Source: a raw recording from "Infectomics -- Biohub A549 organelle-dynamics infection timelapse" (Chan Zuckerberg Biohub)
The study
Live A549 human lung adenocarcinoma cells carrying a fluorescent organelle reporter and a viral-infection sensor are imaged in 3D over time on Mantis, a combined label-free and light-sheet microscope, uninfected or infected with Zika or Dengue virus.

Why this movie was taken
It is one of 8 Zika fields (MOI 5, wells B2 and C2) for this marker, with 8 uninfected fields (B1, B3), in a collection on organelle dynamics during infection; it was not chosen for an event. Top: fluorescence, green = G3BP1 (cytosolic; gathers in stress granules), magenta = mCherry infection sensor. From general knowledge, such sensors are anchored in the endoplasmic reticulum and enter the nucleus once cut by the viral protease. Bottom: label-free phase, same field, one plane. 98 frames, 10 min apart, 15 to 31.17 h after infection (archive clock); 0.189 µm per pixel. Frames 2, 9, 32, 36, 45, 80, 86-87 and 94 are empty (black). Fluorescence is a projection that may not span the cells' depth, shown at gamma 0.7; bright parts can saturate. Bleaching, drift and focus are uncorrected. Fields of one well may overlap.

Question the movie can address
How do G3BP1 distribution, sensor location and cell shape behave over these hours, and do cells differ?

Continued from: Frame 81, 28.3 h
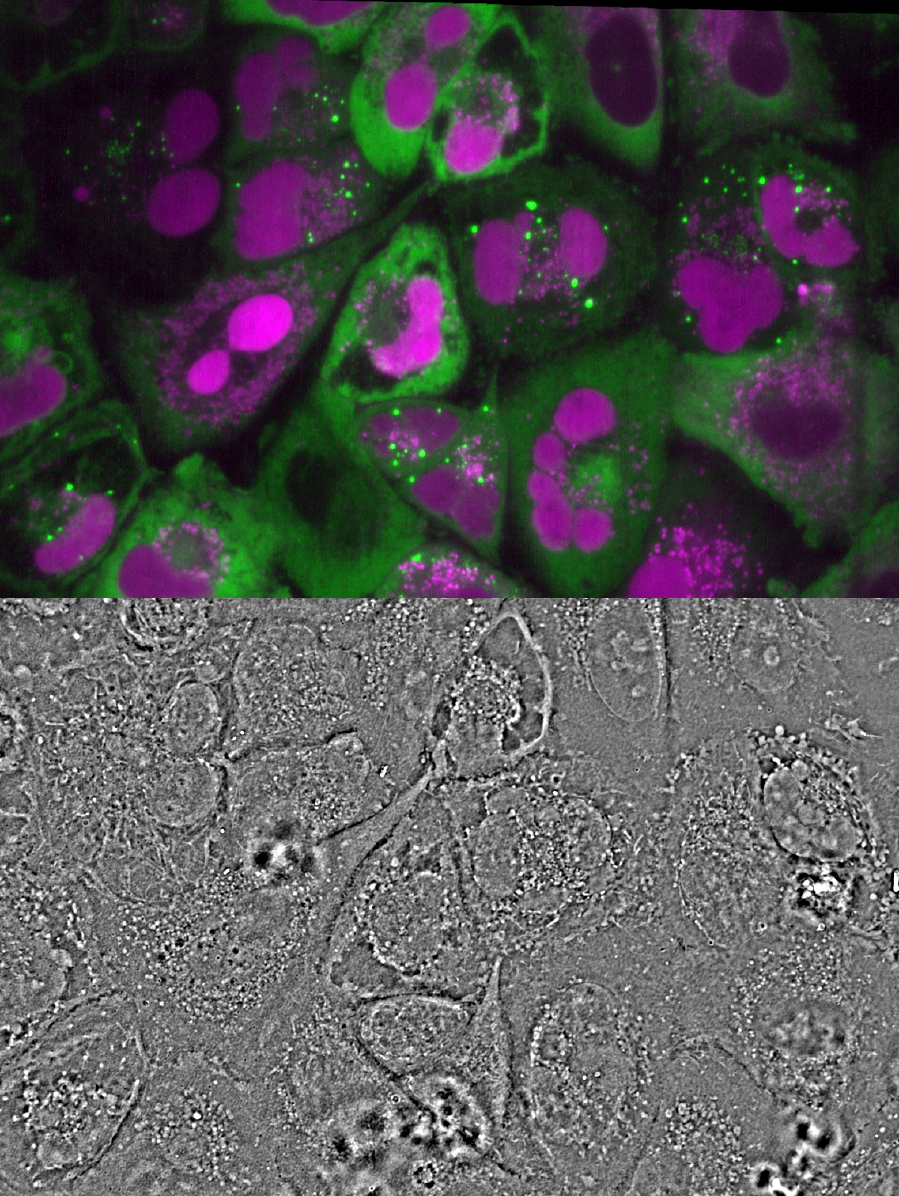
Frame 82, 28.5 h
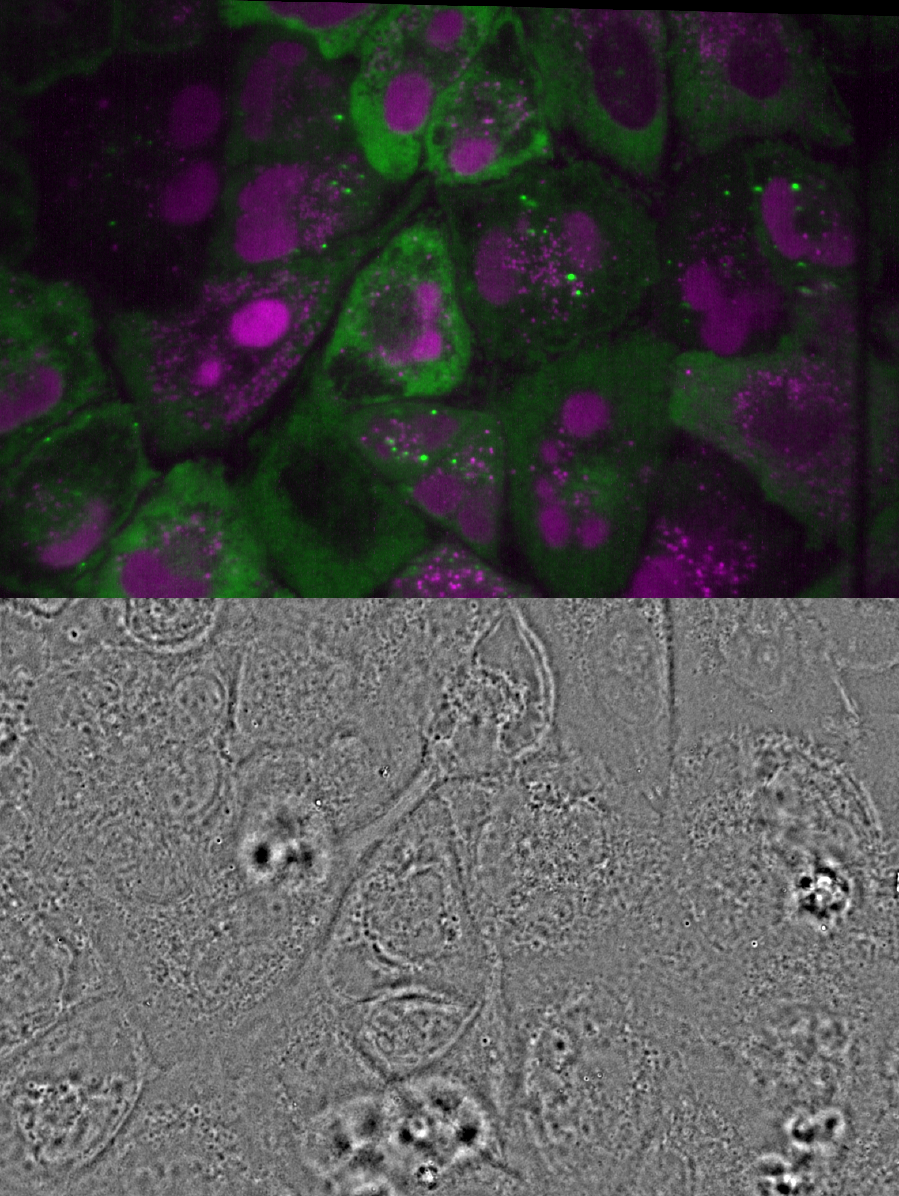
The layer holds steady over these 10 minutes: no cell clearly rounds, blebs or detaches. Vacuolation continues in the triangular cell, where G3BP1 is still excluded from the corner cavity and phase still shows a scalloped border between it and the crowded organelles. The upper-pair cell also keeps its large vacuole in phase.

Nuclear sensor dims and many G3BP1 foci disappear across most cells at once, which points to a lower, dimmer focal plane rather than sensor loss or granule dissolution. The central cell and small-cell cluster still contain bright foci, so their stress probably persists. Sensor-positive debris beside the curved nucleus at right leaves the plane while its refractile clump remains, again placing it above the layer.

In the multinucleate cell, the nuclear bodies separate near their bases, with mCherry puncta between some of them. Cytoplasm therefore probably reaches between these bodies, favouring separate nuclei or very deep lobes, but not proving either.

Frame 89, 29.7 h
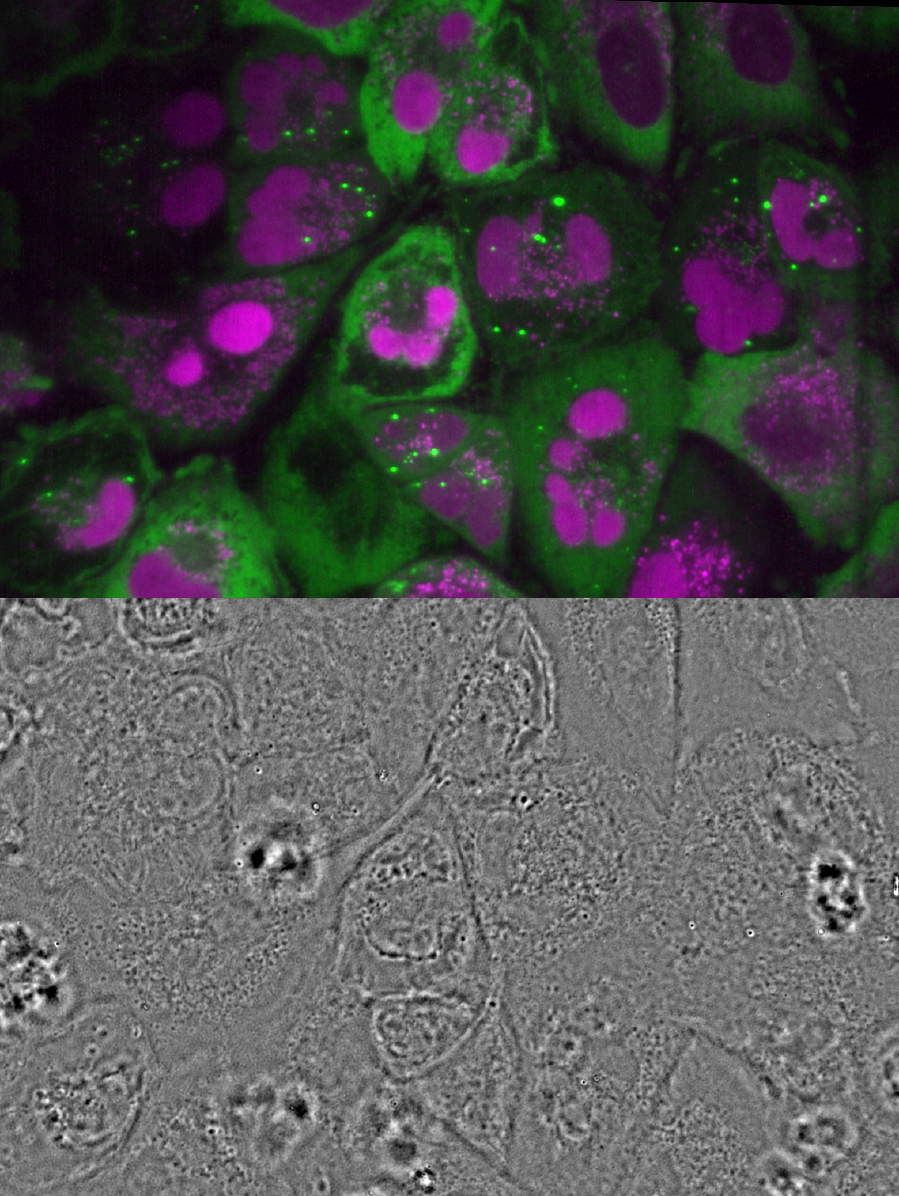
Vacuolation reverses in one cell as it spreads in another. In the upper-pair cell, the cavity is still distinct at 29.0 h, but by 29.5 h it has largely collapsed: G3BP1 and mCherry puncta reoccupy its space, leaving only a thin side space. Nuclear sensor persists and no clear burst of G3BP1 foci follows, so even about 6 h of vacuolation can reverse, probably by emptying or fluid loss, without granule assembly.

The triangular cell follows the opposite course. Its corner cavity joins further spaces until they nearly encircle the nucleus by 29.7 h. The nucleus looks more compact and brighter, perhaps squeezed by the swelling compartments, though focus may add to this.

Vacuolation instead ends in death in the sensor-positive left-edge cell. G3BP1-free spaces widen beside its nucleus at 28.8–29.0 h, and by 29.5 h it has broken into a refractile clump, probably by apoptosis. It had earlier carried a large G3BP1 body and a few bright foci, so it was stressed before it failed. The foci-bearing central and small-cell cluster cells survive, so neither vacuoles nor foci fix when a cell dies.

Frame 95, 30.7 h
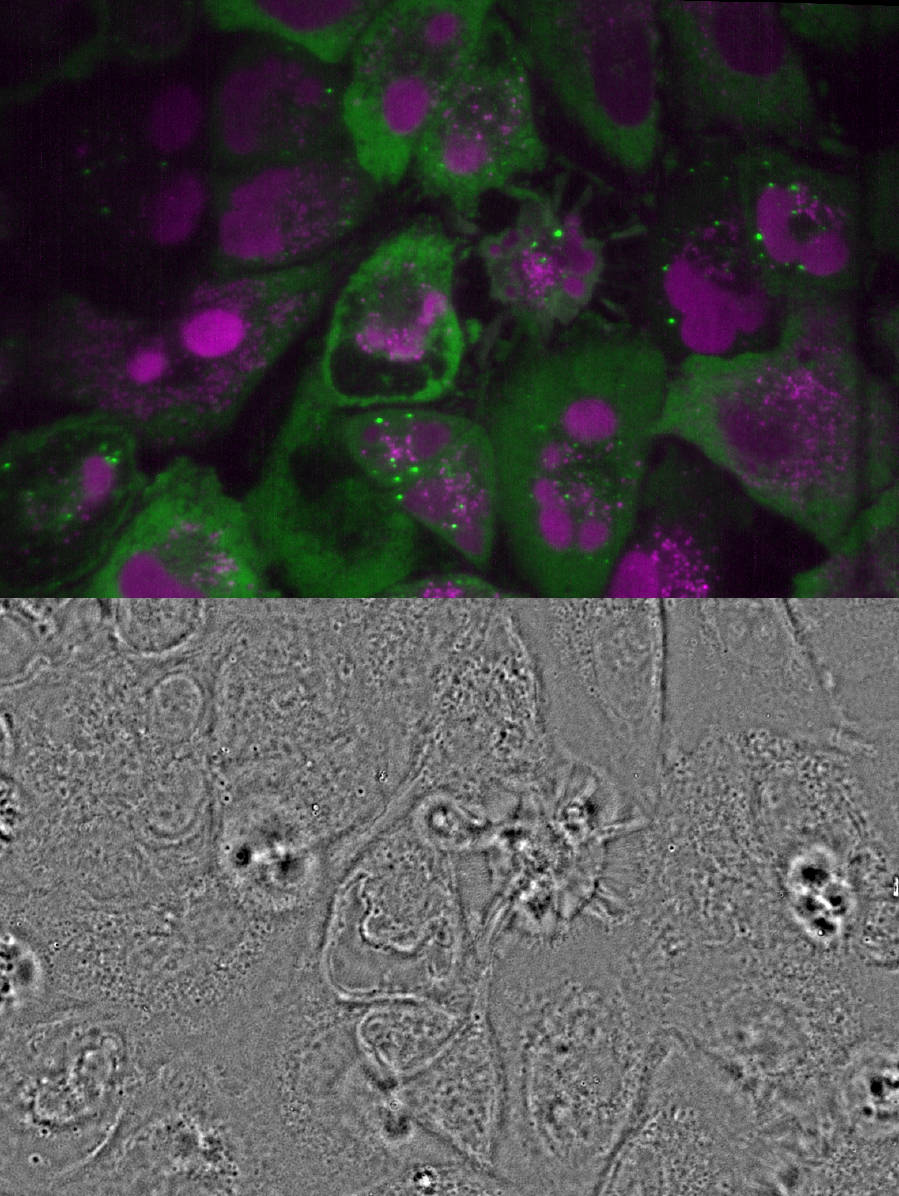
The central two-nucleus cell, which recovered from vacuolation at about 21 h and carried G3BP1 foci ever since, now dies. It is still spread at 30.3 h, but by 30.7 h it has collapsed into a small blebbing body. Retraction fibres mark its former adhesions, and bare gaps open around it. The sensor sits in several rounded bodies, suggesting nuclear fragmentation, so apoptosis driven by actomyosin contraction is likely. Some bright G3BP1 foci survive the collapse. Its earlier recovery was therefore only a reprieve: about 9 h of apparently sustained stress preceded death, though the movie cannot show that stress or virus caused it.

In the triangular cell, G3BP1 refills the flank beside the nucleus by 30.2 h while a large cavity persists at the base, so its vacuoles probably merge or partly empty. Its patchy nuclear sensor at 30.7 h may reflect the lower, dimmer focal plane. The upper-pair cell loses its last side space by 30.7 h, apparently completing its recovery without obvious foci.

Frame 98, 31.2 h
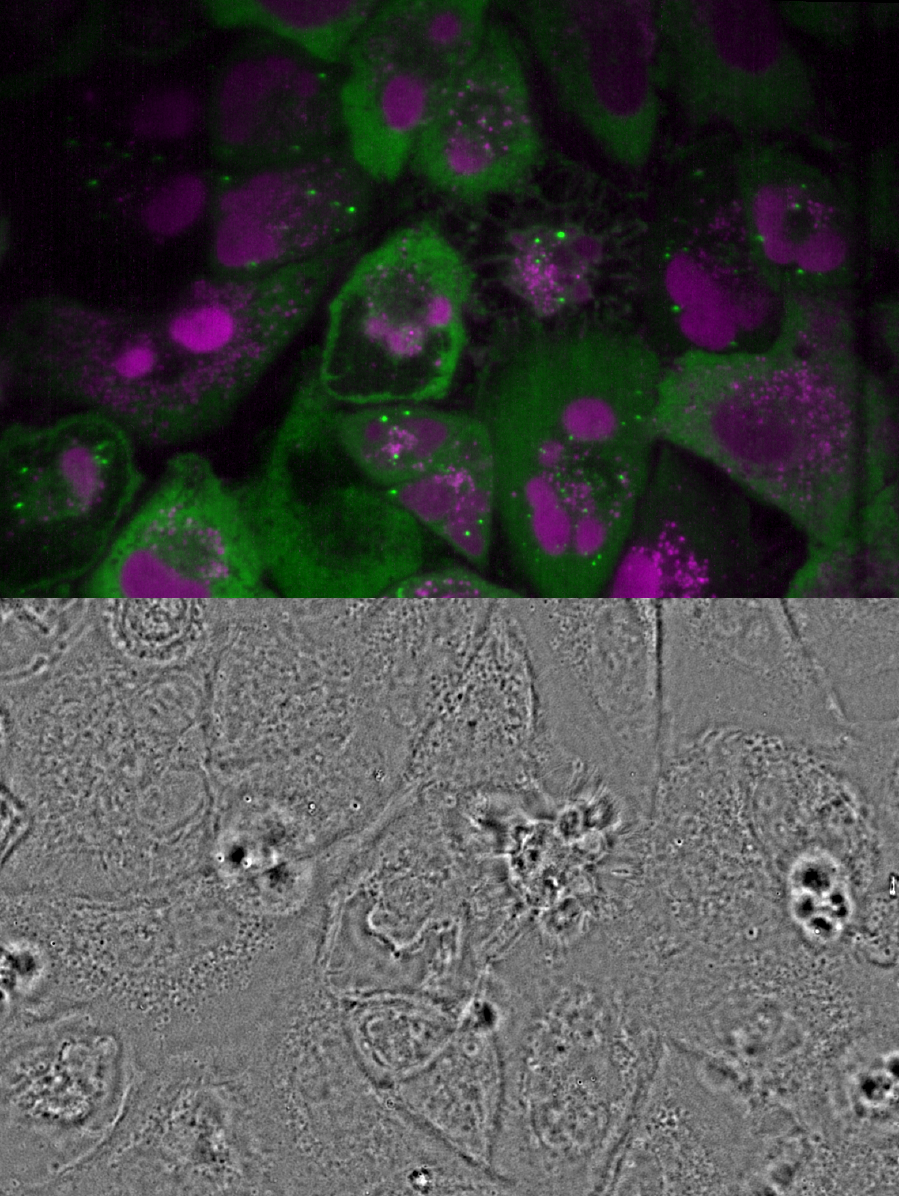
The central cell's death moves past active collapse. Its body stays contracted and refractile, but its diffuse G3BP1 and rounded sensor bodies fade while bright G3BP1 foci and mCherry puncta persist. This probably means soluble protein is leaking through a failing membrane (secondary lysis), though lifting out of the plane could also dim it. Its retraction fibres thin into a fine web over the gap, and no neighbour has clearly closed it.

In the triangular cell, the large basal cavity persists and reaches a little further up one flank by 31.2 h, while G3BP1 keeps the opposite flank. Sensor remains in compact bodies inside an intact G3BP1 rim, so the cell probably survives. The lower-left cell shows both G3BP1 foci and peripheral spaces, so the two states can coexist.

The foci of the upper-left daughters blur and return between 30.8 and 31.2 h; they have carried foci since about 21 h, so this is focus rather than new granules. Over the movie, most cells seen dying from about 22 h had shown foci or vacuoles first, but cells with the same signs also survive, so nuclear sensor, vacuolation and foci remain poor predictors of when a cell dies.

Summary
Zika virus replicates on ER membranes, where its protease should release the sensor to enter the nucleus, while translational stress can gather G3BP1 into granules. At 15.0 h most cells already hold nuclear sensor and diffuse G3BP1, so the onset of cleavage was missed in them; two upper-left daughter cells show it later, as sensor moves from around the nucleus into it between about 18 and 24 h. Two cells are in mitosis by 16.2 h, a third probably at 19.7–20.0 h, and one division probably regresses by 18.2 h. G3BP1 foci, probably stress granules, appear in a small-cell cluster around 16 h and roughly double across the layer between 20.7 and 21.0 h, often persisting for hours. Large vacuoles swell from about 16.5 h in a pair on the right, then in further cells from 19 h. They clear in the central cell by 21.0 h, in the lower cell of the pair by 24.2 h and in an upper-pair cell by 30.7 h, but persist in the triangular cell at 31.2 h. Scattered cells contract and bleb, probably by apoptosis: two sensor-negative cells at 22.5–23.3 h, others at 16.2, 22–23 and 26–29.5 h, and the central cell by 30.7 h. Most of the layer stays spread.

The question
This movie answers it partly. Cells clearly differ. G3BP1 stays diffuse in some and forms lasting foci in others (18.5, 24.7 and 28.3 h). The sensor is mainly nuclear in most cells, perinuclear around darker nuclei in some, and undetectable in a few (18.5 h). In two uninfected fields nuclei stay darker than the surrounding sensor, and the sampled frames show no large vacuoles and no comparable rise in foci; another field of the same infected well shows all three changes, so they are probably linked to infection. Shape ranges from stably spread to vacuolated (28.3 h) to collapsed (31.2 h). Nuclear sensor occurs with or without foci. Most cells seen dying from about 22 h had foci or vacuoles first, but others with the same signs survive or recover. The movie cannot show what the virus caused in any single cell, and varying focus limits counts.

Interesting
1. Vacuolation can reverse. Cavities that nearly encircled the nucleus disappeared in at least two cells without prompt death, suggesting emptying or fluid loss rather than committed paraptosis; yet the left-edge cell broke up within about an hour of vacuolating, and recovered cells could die 2 to 9 h later. Reversal is well supported; the compartment is unknown. ER and endosome markers with a fluid-phase dye could identify it.

2. Foci appeared in several separate cells within 20 minutes at about 21 h, including two daughters whose sensor was just reaching the nucleus and a sensor-negative cell. Two sensor-negative cells formed foci or aggregates and died by 23.3 h; they might be infected cells lacking the reporter, or bystanders. The sequence is clear, its cause is not. Viral RNA or envelope staining, with eIF3 and poly(A) RNA to verify granules, would help.

3. Many cells have multiple or lobed nuclei, some curving around a G3BP1-poor zone, and one division probably failed. Uninfected wells also contain many lobed and multiple nuclei, so most of this is probably A549 background. Whether infection adds to it, through failed cytokinesis or replication compartments, needs membrane and chromatin markers with NS3 or dsRNA staining.

